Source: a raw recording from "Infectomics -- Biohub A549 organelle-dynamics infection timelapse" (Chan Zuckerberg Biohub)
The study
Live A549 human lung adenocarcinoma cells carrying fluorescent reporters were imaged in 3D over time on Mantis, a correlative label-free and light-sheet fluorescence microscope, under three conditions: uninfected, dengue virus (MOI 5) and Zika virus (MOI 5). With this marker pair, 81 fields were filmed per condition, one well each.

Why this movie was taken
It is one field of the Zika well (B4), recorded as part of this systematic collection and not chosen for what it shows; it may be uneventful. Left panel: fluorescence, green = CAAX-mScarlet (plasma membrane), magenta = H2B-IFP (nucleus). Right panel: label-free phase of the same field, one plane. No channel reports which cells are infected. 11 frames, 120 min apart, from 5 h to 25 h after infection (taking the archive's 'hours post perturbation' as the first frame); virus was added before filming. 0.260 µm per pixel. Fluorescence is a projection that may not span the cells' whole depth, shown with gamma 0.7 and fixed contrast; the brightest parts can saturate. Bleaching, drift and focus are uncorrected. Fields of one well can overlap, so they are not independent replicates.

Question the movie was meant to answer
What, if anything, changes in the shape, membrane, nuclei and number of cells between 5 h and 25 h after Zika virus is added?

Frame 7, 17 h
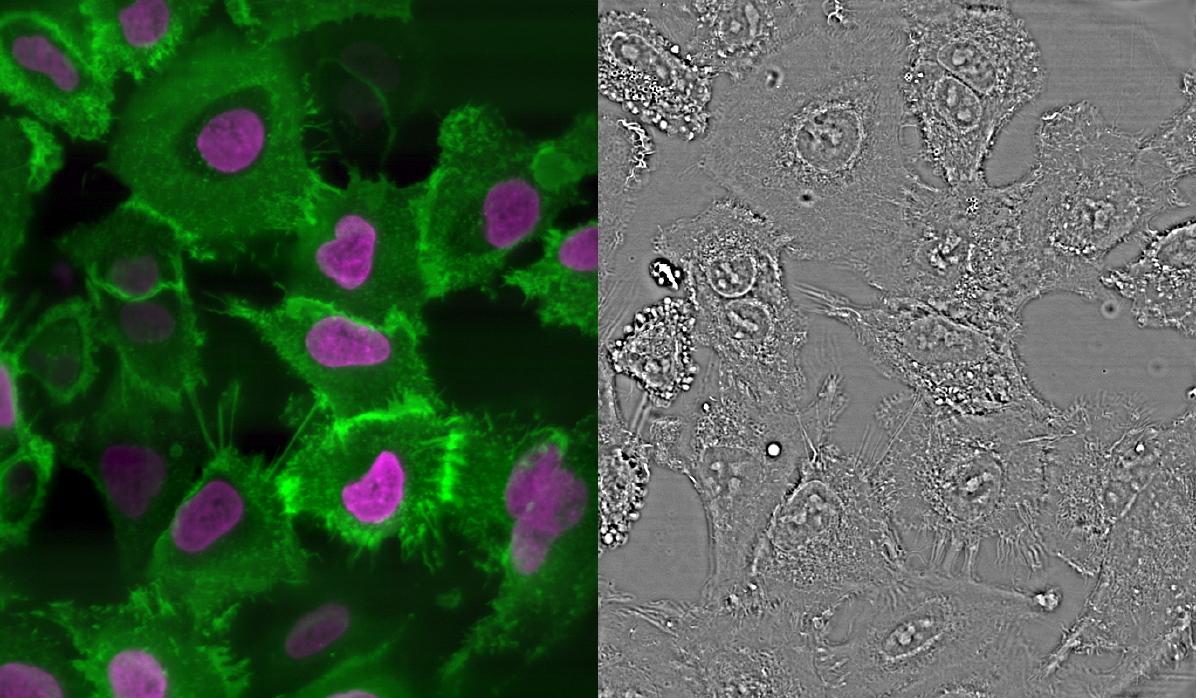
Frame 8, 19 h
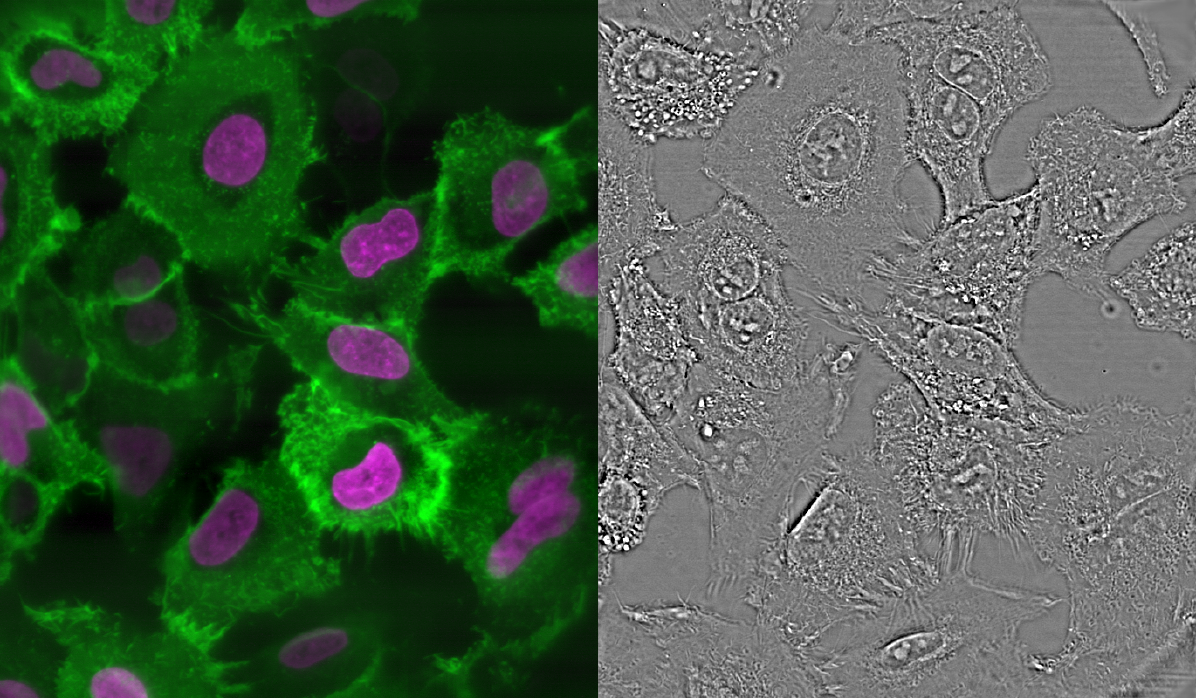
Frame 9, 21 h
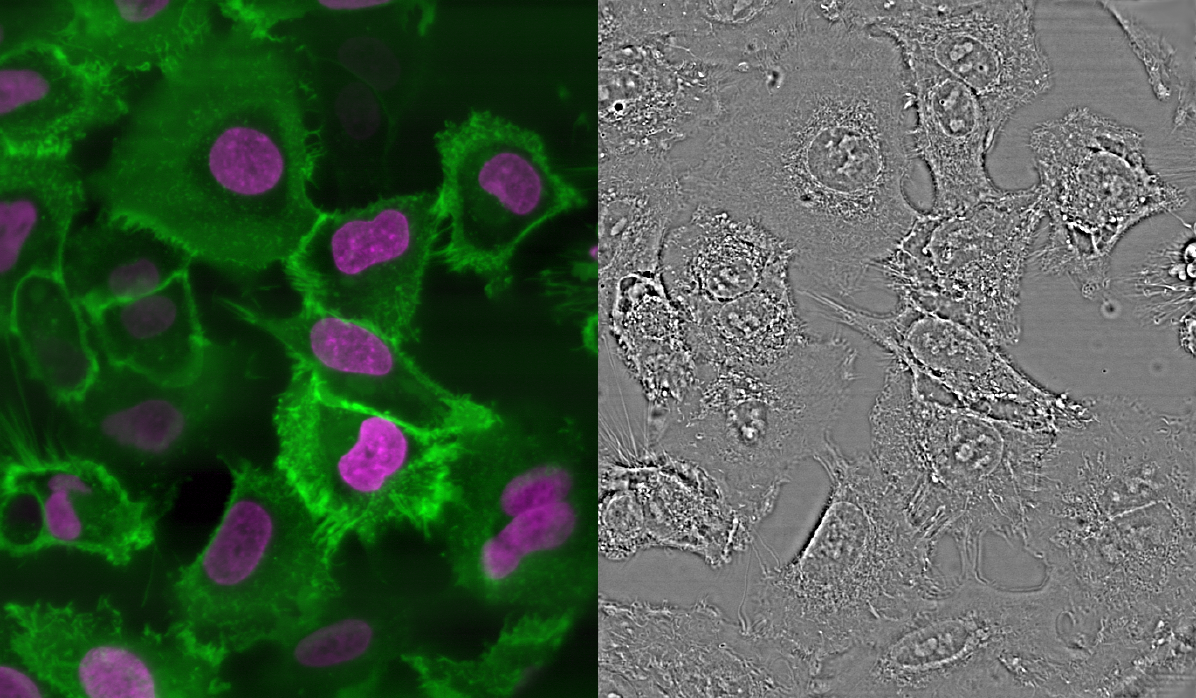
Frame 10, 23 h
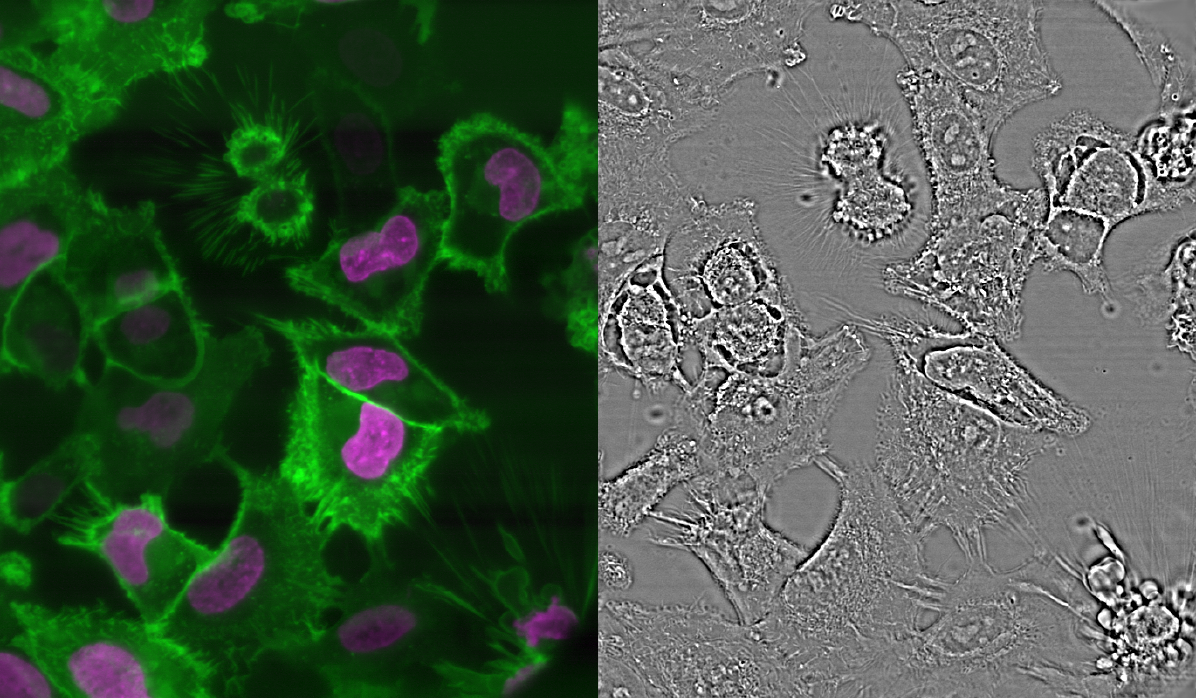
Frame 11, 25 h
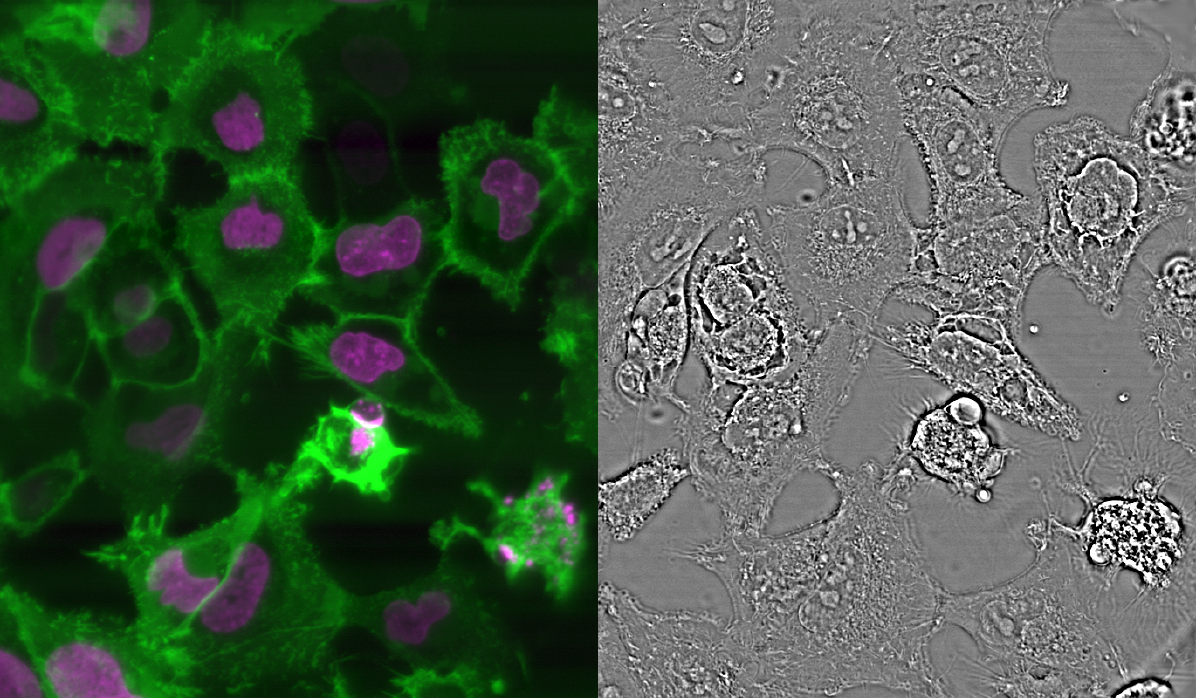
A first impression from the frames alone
Thick perinuclear phase boundaries appear nearly together in cells that are not all neighbours. Through 19 h these cells have low-contrast interiors in phase. From 21 to 23 h, sharp boundaries enclose the nucleus and granular cytoplasm in several cells across the field, and they persist at 25 h while the cells stay attached. The onset is close in time despite different shapes, neighbours and H2B levels, which would fit a shared clock such as one synchronous round of infection at MOI 5. The summary reports weaker or no such change in three uninfected fields. A well-wide shift in osmolarity, temperature or focus could also synchronise it. The boundary could be an organelle-excluding zone, dilated ER or a steeper cell body.

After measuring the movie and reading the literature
Dark fluid-like clefts ring nuclei after Zika virus
About a day after Zika virus was added, five cells in one field developed dark, fluid-looking gaps around the nucleus and its surrounding granules, a form not found in two uninfected fields and probably the cell vacuolation already known for Zika virus, although no marker of infection or of the gaps' contents was available to test this.

Three things could not be tested: whether these cells are infected, what fills the clefts, and their 3D form. There is also only one well per condition. What follows is therefore an association with the Zika well.

Between 21 and 23 h after Zika virus was added, all five cells named by the first reader change their interior. At 17-19 h their cytoplasm is granular and flat in phase. By 23 h dark clefts, edged and crossed by bright strands, surround a core of nucleus and granules; they persist at 25 h while the cells stay attached. Thick dark area near the nucleus rises from at most 3.9% through 21 h to 7-12% at 23 h. First arcs are seen by eye at 21 h, but the measurement moves clearly only at 23 h.

Flat cells in the same frames keep their appearance and the background does not jump, so a global focus or display change is not the main cause; a fall in fine detail at 23 h leaves mild defocus possible. A single phase plane and a fluorescence slab could, however, turn a local height change into an apparent boundary. Most clefts lie inside the CAAX outline by eye. The upper-right nucleus becomes kidney-shaped.

In shuffled crops at 23 h, strong rings were scored in 5 of 14 nuclei here, 2 of 23 in a second Zika field (perhaps one cell), 0 of 13 in a third, 0 of 36 uninfected and 0 of 15 dengue. I had seen the fields, so blinding was partial. The automatic score agrees in direction but counts debris. A foamy cell in the dengue field shows that vacuolation of another form occurs there.

The shared-clock idea is weak. Three of the five cells touch and two are sisters; other cells in the field never change; a similar cell appears at 17 h in another field of the well, and a rounded, ringed cell from 11 h in a second.

The best inference is the Zika vacuolation already described, probably ER-derived, around a compacted perinuclear zone, with timing near the A549 impedance decline. The main rival is contraction: CAAX turns from sheet to outline in the same cells. The archive's phase volume could separate them; ER and dsRNA staining could identify clefts and infected cells. The record reports nothing of this. Nearest opened paper: PMC6971992. Only the crescent layout and fast live onset were not found in print.

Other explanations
1) Contracting, taller cells whose organelle core rises above thin cytoplasm (0.2). For: CAAX turns from a filled sheet to a bright outline in the same cells at 21-25 h; a projected slab and a single phase plane could make a height change look like an internal boundary. Against: crossing strands; crescents inside the outline by eye. May coexist with vacuoles. The z-stack test could not be run.
2) Cytoskeletal cage or organelle-exclusion zone without true vacuoles: cannot be told from the lead here; for: indented nucleus and granular core. Counted separately (0.1).
3) Osmolarity, temperature or light stress on the well or this field (0.08). For: near-synchrony in one field, no second Zika well, main field much more affected than its neighbours. Against: unaffected cells in the same frames; other wells not affected.
4) Global focus or display change (0.02). Unchanged neighbours and background argue against it as the main cause; a fall in fine detail means mild defocus may contribute.
5) Ordinary pre-death or mitotic rounding (under 0.05). Ringed cells stay attached and spread for 2-4 h; dividing and dead cells look different.

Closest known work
Nearest opened: PMC6971992 (review, passages), which summarizes time-lapse and EM evidence of extensive ER-derived vacuoles and paraptosis-like death in Zika-infected cells; same virus and kind of change, no A549 phase data in the passages read.
PMC7508361 (opened, passages): Zika in human myoblasts, paraptosis-like vacuolization with ER changes by EM at 48 h; different cell and time. It cites Monel et al. 2017 EMBO J.
PMC9555206 (opened, passages): 217 of 247 Zika-infected neural progenitors vacuole-positive; fixed cells.
PMC9431523 (opened, passages): Zika in A549, impedance declines from about 24 h at MOI 1; same cell line and timing, no subcellular form.
PMC11496782 (opened, passages): label-free phase of JEV-infected Vero cells, dark oval perinuclear convoluted membranes at 24 h; closest optics, different virus and shape.
PMC13517270 (opened, one passage): Zika replication compartment typically toroidal.
Not read: Monel 2017 (PMC5470047; id confirmed by the reference list) and an id recalled for Cortese 2017 (PMC5340982; id unverified); neither is in the open collection.
Left as new: only the crescent layout and its 2-4 h onset in live label-free A549 cells.

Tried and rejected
Whole-field dark fraction: rises in the main field (2.2 to 5.0% from 21 to 23 h) but also in the dengue field (1.1% at 15 h to 3.1% at 25 h) and the other Zika fields, and includes debris and rounded cells, so it cannot show Zika specificity.
Automatic nucleus score: debris gives false positives (main 3/16 and 3/17 above 4% at 9 and 11 h; dengue 4/14 at 7 h; uninfected other8 one each at 17, 21, 25 h), so it was paired with shuffled crops. Those were only partly blind: I had seen all the fields, there was one scorer, and only 23 h was covered across conditions.
CAAX radial profiles: no consistent change.
A rounded cell with concentric rings in other2 is visible from 11 h; I left it out as a rounded cell, but it is a ring-like form that does not fit a 21-23 h onset. The ringed 17 h cell in other3 is gone from its crop by 23 h, fate unknown. One dengue cell at 25 h is foamy with many round vacuoles, a different form, but it shows that vacuolation is not confined to the Zika well.
Not run: third uninfected field (movie limit), z-stack, staining.

